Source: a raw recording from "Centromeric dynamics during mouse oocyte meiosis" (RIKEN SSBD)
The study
The data set holds confocal time-lapses of mouse oocytes in meiosis, on SUMO, PIAS ligases, Sgo2 and PP2A at centromeres, and on centromeric cohesion.

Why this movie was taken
It is one of a group of recordings of oocytes expressing tagged SUMO2 or SUMO3, in conjugatable (gg) or non-conjugatable (ga) form, or UBC9, the SUMO-conjugating enzyme. Going by the folder name, this oocyte expresses SUMO3ga, the form that cannot be attached to other proteins, presumably as a comparison for the conjugatable form. Green is the tagged SUMO; magenta is not named for this set and is probably H2B-mCherry (chromosomes). It is one of two recordings in the session, probably consecutive parts. Each frame is a maximum projection of 10 planes 2.7 µm apart, so depth is lost. There are 15 frames, about 9.41 min apart, from 0 to 131.7 min; the field is 30 µm (0.085 µm per pixel). The meiotic stage at the first frame is not recorded. Whole-field jumps are probably microscope re-centring. Contrast is fixed per channel for this movie alone, so a weak channel can show mostly background; bleaching is uncorrected. The recording was not chosen for its content and may be uneventful.

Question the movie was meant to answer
Not stated; probably, where is SUMO3 that cannot be conjugated found in the oocyte relative to the chromosomes, and does this change over time?

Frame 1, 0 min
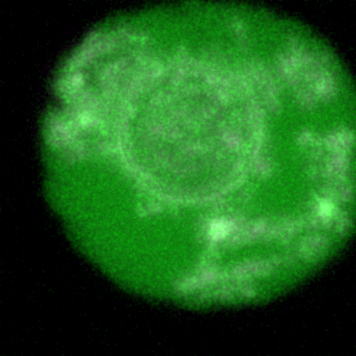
The system is the nucleus of a mouse oocyte, its germinal vesicle, still closed and holding a large pool of SUMO3ga. In SUMOylation, UBC9 and PIAS ligases attach SUMO to target proteins, including some at chromosomes and centromeres. This oocyte probably expresses tagged SUMO3ga, which cannot be attached, so the experiment asks where SUMO goes without conjugation. Localisation that needs attachment should be lost, while diffusion, import and non-covalent binding can remain.

SUMO3ga fills a nucleus about 27 µm wide, and the surrounding cytoplasm is dark at this contrast. So small a protein can probably pass nuclear pores slowly, so this excess suggests import or retention inside. A round nucleolus about 12 µm across sits within, ringed by chromatin in the probable H2B channel, and strands and patches of chromatin run on to the nuclear edge. In other work on mouse oocytes, chromocentres, which carry pericentromeric DNA, gather at the nucleolus late in growth (PMC10380668), so the brightest H2B foci here are probably chromocentres.

SUMO3ga is about 1.4 times brighter over chromatin than in the free nucleoplasm, with peaks at these foci and along the nucleolar rim, which suggests weak non-covalent binding. A notch in the nuclear outline shows that the envelope is folded.

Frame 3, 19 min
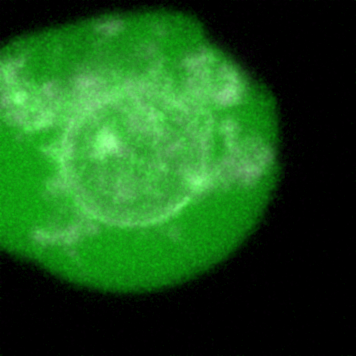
The germinal vesicle changes shape while keeping its barrier, so the oocyte is still before nuclear envelope breakdown over these 19 minutes. The notch in the nuclear outline has nearly smoothed by 9 min, and by 19 min the nucleus has a new shoulder and has become narrower, from about 26 to 24 µm across its short side. Cytoskeletal forces on the envelope could produce this, as could a softening lamina or rotation of a nucleus that is not quite round; the movie labels none of these.

The nucleolus stays about 12 µm wide and keeps its chromatin rim. Bright H2B foci change place around it: one outside the rim at first touches it by 9 min, and by 19 min a bright focus overlies the nucleolus in projection. The chromatin probably turns with the nucleus or slides over the nucleolar surface, and the projection cannot show whether anything entered.

SUMO3ga is not lost from the nucleus, and the cytoplasm stays dark, which fits an envelope that still holds the protein in. It remains brighter at the H2B foci and rim, so a pool of unattached SUMO3 keeps its association with chromatin, probably through non-covalent binding.

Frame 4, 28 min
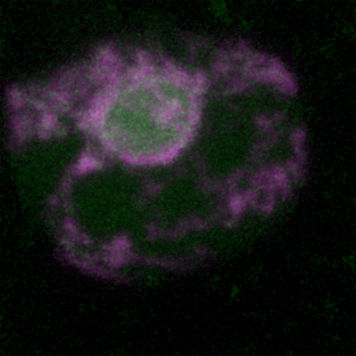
The germinal vesicle has lost its barrier: nuclear envelope breakdown falls between 19 and 28 min, and most of the free SUMO3ga has escaped into the much larger cytoplasm, where it is diluted almost to background. The nucleoplasm loses roughly 85% of its tag while H2B-marked chromatin becomes brighter and more compact, so a general dimming is unlikely. Rising CDK1 activity is the usual cause of breakdown, though nothing here reports it.

The opening is recent. A faint residue of tag still fills a sharply bounded area about 26 by 22 µm, and chromatin strands still lie along that boundary, so the nuclear outline outlasts the permeability barrier. Clear spaces between the strands are nucleoplasm emptied of tag.

The nucleolus has shrunk from about 12 to 8 µm across and its chromatin rim has thickened, so its disassembly has probably begun. It loses only about half its SUMO3ga and is now the brightest site of the tag. Slow release from a dense compartment, or non-covalent binding to nucleolar proteins, could hold it there. Chromatin also keeps more tag than the nucleoplasm.

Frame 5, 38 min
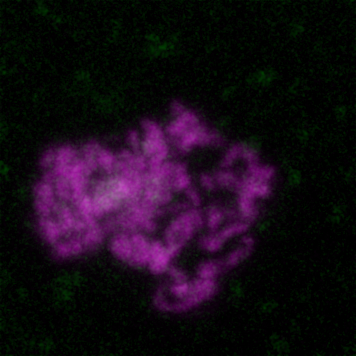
The oocyte is resuming meiosis: its nucleolus has lost its form and its chromatin is condensing into chromosomes. The round nucleolus and its rim are gone, and H2B now marks thick, lobed strands and loops, brighter and gathered into a mass about 20 µm wide instead of about 25 µm. Individual bivalents still cannot be counted. The compaction probably reflects condensin activity under rising CDK1. With the envelope open, the forming chromosomes can also be drawn together by cytoplasmic filaments, which are unlabelled here.

The tag retained in the nucleolus has largely dispersed. An elongated trace a few µm long within the densest chromatin is probably the nucleolar remnant.

SUMO3ga has not left the chromosomes completely. A weak signal follows the chromatin mass and averages about 4.5 times the cytoplasm next to it, although it has dropped sharply since 28 min. Slow release of the nuclear pool, or non-covalent binding to chromatin proteins, could explain this residue. It is unevenly spread and cannot be assigned to centromeres, which are unmarked.

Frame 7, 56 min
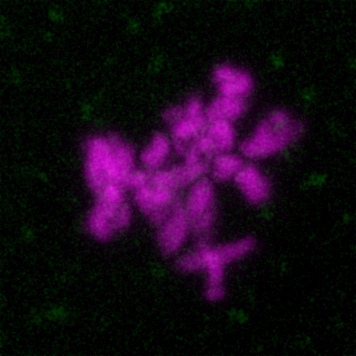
The oocyte is turning its chromatin into separate, compact bivalents, the paired homologues of meiosis I, as expected in early prometaphase. At 47 min much of the chromatin is still joined in thick strands, but by 56 min it has resolved into smooth, brighter rods and lobes a few µm long, including a Y-shaped body that may be one bivalent or several overlapping. The shorter, denser shapes fit condensin-driven compaction, with topoisomerase II probably removing tangles. Overlap in projection still prevents counting the expected 20.

The whole group still spans about 20 µm, so chromosomes are individualising rather than gathering. No metaphase plate has formed.

The nucleolar trace of SUMO3ga no longer stands out at 47 min. The weaker signal over the chromosomes outlasts it: at 47 min it still follows their outline, at nearly three times the level beside them, and by 56 min it is a faint haze. It fades while H2B brightens, so bleed-through cannot account for most of it; a pool of unattached SUMO3 is probably leaving chromatin as it condenses. No centromere-like foci appear within the haze. The other weak tag sites are small patches in the cytoplasm.

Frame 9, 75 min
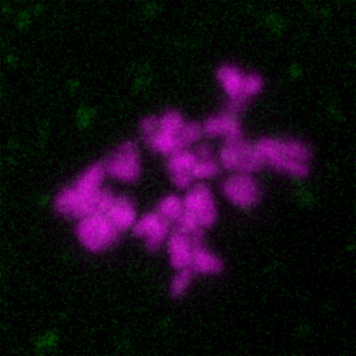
The bivalents are moving relative to one another as well as compacting, which suggests that spindle microtubules have begun to push or pull on them. At 66 min a chromatin bridge still crosses the middle of the group; by 75 min it has given way to a gap about 3 µm wide, with chromosomes on all sides. The group has lengthened slightly, from about 20.5 to 22 µm, and narrowed from about 16 to 14 µm. In other work on mouse oocytes, microtubules first form a spherical spindle, and chromosomes move along its surface to the rim of the future equator, the prometaphase belt (PMC12457643). This clearing could be an early step toward that, but microtubules are unlabelled, and rotation in projection could also open a gap.

A forked outer body now shows two parallel strands, probably the arms of one bivalent, while several bivalents still overlap in one dense cluster. There is no metaphase plate.

SUMO3ga leaves only a faint haze over the chromosomes, less than twice the level beside them, and no foci that could mark centromeres. Its brighter patches lie mostly in the cytoplasm.

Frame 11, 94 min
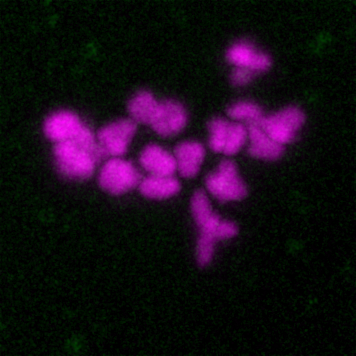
The bivalents have become more separate and compact, and the oocyte is still in prometaphase. By 85 min the lobed bivalent farthest out from the group has lost its thin link to its neighbours, and by 94 min most chromatin forms smooth bodies 2–4 µm across with clear gaps between them. Condensin compaction and untangling by topoisomerase II probably continue, but overlap still prevents a count of 20.

The central gap shrinks by 85 min and is largely closed by 94 min as neighbouring bivalents shift into it, which weakens my reading of it as the start of a belt. The group still spans about 22 µm, and the dense cluster at one end moves farther than the bivalents at the other. Turning the whole set within the image does not account for this, so tilting in depth, or unlabelled microtubules jostling individual chromosomes, is more likely. No plate has formed. The Y-shaped body keeps its form as its neighbours separate from it, so it is probably a single bivalent.

SUMO3ga forms no foci on the chromosomes; only a faint haze over them remains. Some weak cytoplasmic patches seem to persist and drift, perhaps as aggregates or vesicles.

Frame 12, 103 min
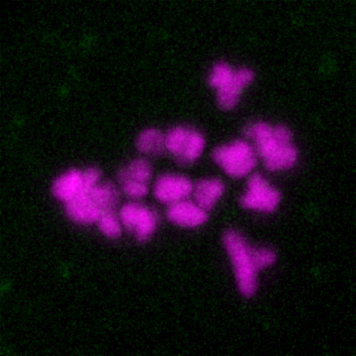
The bivalents now move mostly as one set while they keep separating. The dense cluster at one end, the Y-shaped body and the outermost three-armed body all turn around the centre in the same sense by roughly 15°, on top of a common drift of about 3 µm. The Y-shaped body's long axis tilts the same way, as expected if the whole set turns. Cytoplasmic flow, rotation of a forming spindle or rolling of the oocyte could turn the group, while stage re-centring could explain the drift but not the turn.

Local motion remains: the Y-shaped and triangular bivalents pull clear of the central ones, and a small lobe emerges from the dense cluster. Microtubules probably act on individual bivalents, although tilting also reveals hidden lobes. The outermost body now shows three arms, possibly one bivalent with its homologues joined at a chiasma. The group still spans about 21 µm with no plate, so prometaphase continues.

SUMO3ga still shows no foci at the chromosomes or possible centromeres, and the haze over them is barely above the cytoplasm.

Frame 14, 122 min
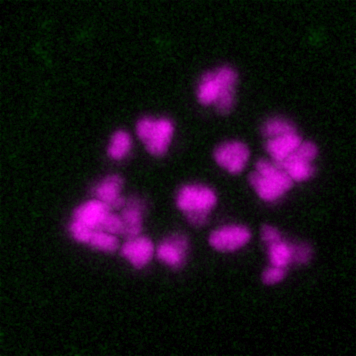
The bivalents are spreading into an open, roughly ring-shaped arrangement, so prometaphase forces now seem to redistribute them as well as turn the set. Inner bivalents packed together at 103 min begin to part by 113 min. By 122 min most lie around the outside, leaving two isolated inside, at least in projection. One oval bivalent has moved about 3 µm relative to the group, and its distance from its central neighbour has grown from about 2.5 to 4 µm. The whole group widens only from about 21 to 22 µm while its bivalents come to lie on average about 15% farther from its centre, so mostly the interior has opened.

The outer bodies keep turning in the same sense, by about 14° in all, but rotation in the image plane cannot separate neighbours; tilting could contribute. This revives the belt idea I weakened at 94 min, with unlabelled microtubules probably moving the bivalents out to the surface of the forming spindle. The Y-shaped bivalent now has a bright middle and dimmer arms, probably because it is tilting in depth.

No plate has formed, and SUMO3ga shows no foci on the chromosomes.

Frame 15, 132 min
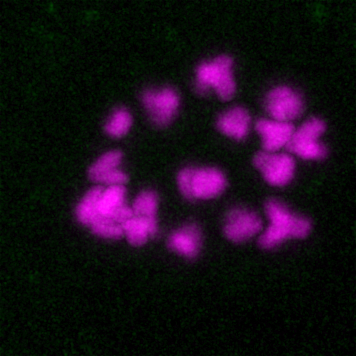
The bivalents continue to arrange themselves around an open centre, strengthening the prometaphase-belt reading. The more peripheral of the two inner bivalents moves outward: its distance from the central one grows from about 4.8 to 5.7 µm, while it closes on the three-armed body, leaving one bivalent clearly isolated inside. One dense outer group resolves into four bodies, while another cluster still overlaps and prevents a count of 20. The set still spans about 22 µm, so this is redistribution rather than expansion. Unlabelled microtubules probably move the bivalents over the surface of the spindle, although the projection could show a shell as a ring.

Bivalents also reorient individually: the Y-shaped one regains evenly bright arms, supporting tilting, while the oval one beside it becomes rounder and dimmer. The shared shift of about 2 µm could be drift or re-centring.

About 105–115 minutes after envelope breakdown, no plate has formed. This is not a delay: in other work mouse oocytes take about 3.4 h from breakdown to build a stable bipolar spindle (PMC7253481). SUMO3ga shows no chromosomal or centromeric foci, but dilution and bleaching could hide weak binding, and only the conjugatable form at the same stage can show whether conjugation matters.

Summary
A mouse oocyte resumes meiosis by opening its nucleus (germinal vesicle), dissolving its nucleolus and condensing chromatin into bivalents, which spindle microtubules probably then arrange. From 0 to 19 min SUMO3ga filled the nucleus, about 27 µm wide, while the nuclear outline changed shape and chromatin ringed the nucleolus.

Between 19 and 28 min the diffuse tag abruptly fell by roughly 85% in the nucleoplasm, most likely because the envelope broke down and free SUMO3ga diluted into the cytoplasm. The nuclear outline could still be seen at 28 min. The nucleolus shrank from about 12 to 8 µm, still holding about half its tag, and had dispersed by 38 min. H2B-marked chromatin formed thick strands, then recognisable bivalents by 56–94 min, probably through condensin and topoisomerase II.

The set turned by about 15° at 103 min and more slowly after that. From 113 to 132 min bivalents parted around an open centre, resembling a prometaphase belt, probably moved by unlabelled microtubules. No metaphase plate or anaphase was seen, as expected less than 2 h after breakdown: a stable bipolar spindle takes about 3.4 h in other work (PMC7253481).

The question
The movie answers this partly. Non-conjugatable SUMO3ga is mainly nuclear before envelope breakdown (0–19 min), diffuse but also brighter over chromatin, including foci and the nucleolar rim. At 28 min most of it is gone, with remnants in the nucleolus and on chromatin. The chromatin signal fades from about 4.5 times the neighbouring cytoplasm at 38 min to about twice at 56 min and 1.25 times at 132 min. No centromere-like foci are seen on the bivalents; the brighter patches are mostly cytoplasmic.

Its distribution therefore changes sharply at breakdown. Whether conjugation is needed for centromeric localisation cannot be settled here: centromeres are unmarked, and dilution, bleaching and fixed contrast could hide weak binding. Nor is the weak prometaphase signal specific to this form. In two oocytes of the same data set with conjugatable SUMO3, chromosomes also carry little tag through prometaphase, and brighten strongly only much later, around and after anaphase I. A telling comparison would follow SUMO3ga through that division.

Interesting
First, SUMO3ga is brighter at chromatin foci and the nucleolar rim at 0 min, and a residue stays on condensing chromatin to about 56 min. The foci are probably chromocentres, which carry pericentromeric DNA. Non-covalent binding to SUMO-interacting proteins could explain this. Bleed-through cannot be the main cause, since the tag falls more than tenfold relative to H2B between 38 and 132 min; slow release of the nuclear pool remains possible for the residue. SUMO3ga lacking its SIM-binding surface would test binding.

Second, the nucleolus keeps SUMO3ga at 28 min after the surrounding nucleoplasm has lost most of it, and a second SUMO3ga oocyte in the data set does the same. A dense compartment may release the protein slowly or bind it. I am fairly sure of the retention, not of its cause. Photobleaching the nucleolus, with free fluorescent protein as control and a nucleolar marker, would separate these.

Third, bivalents open a central space between 103 and 132 min while the set widens only from about 21 to 22 µm. This suggests redistribution over the surface of a forming spindle, as described in other work (PMC12457643), but tilt or a projected shell could mimic it; I am moderately sure. Tracking kinetochores and microtubules in full 3D, with brief nocodazole treatment, would test it.

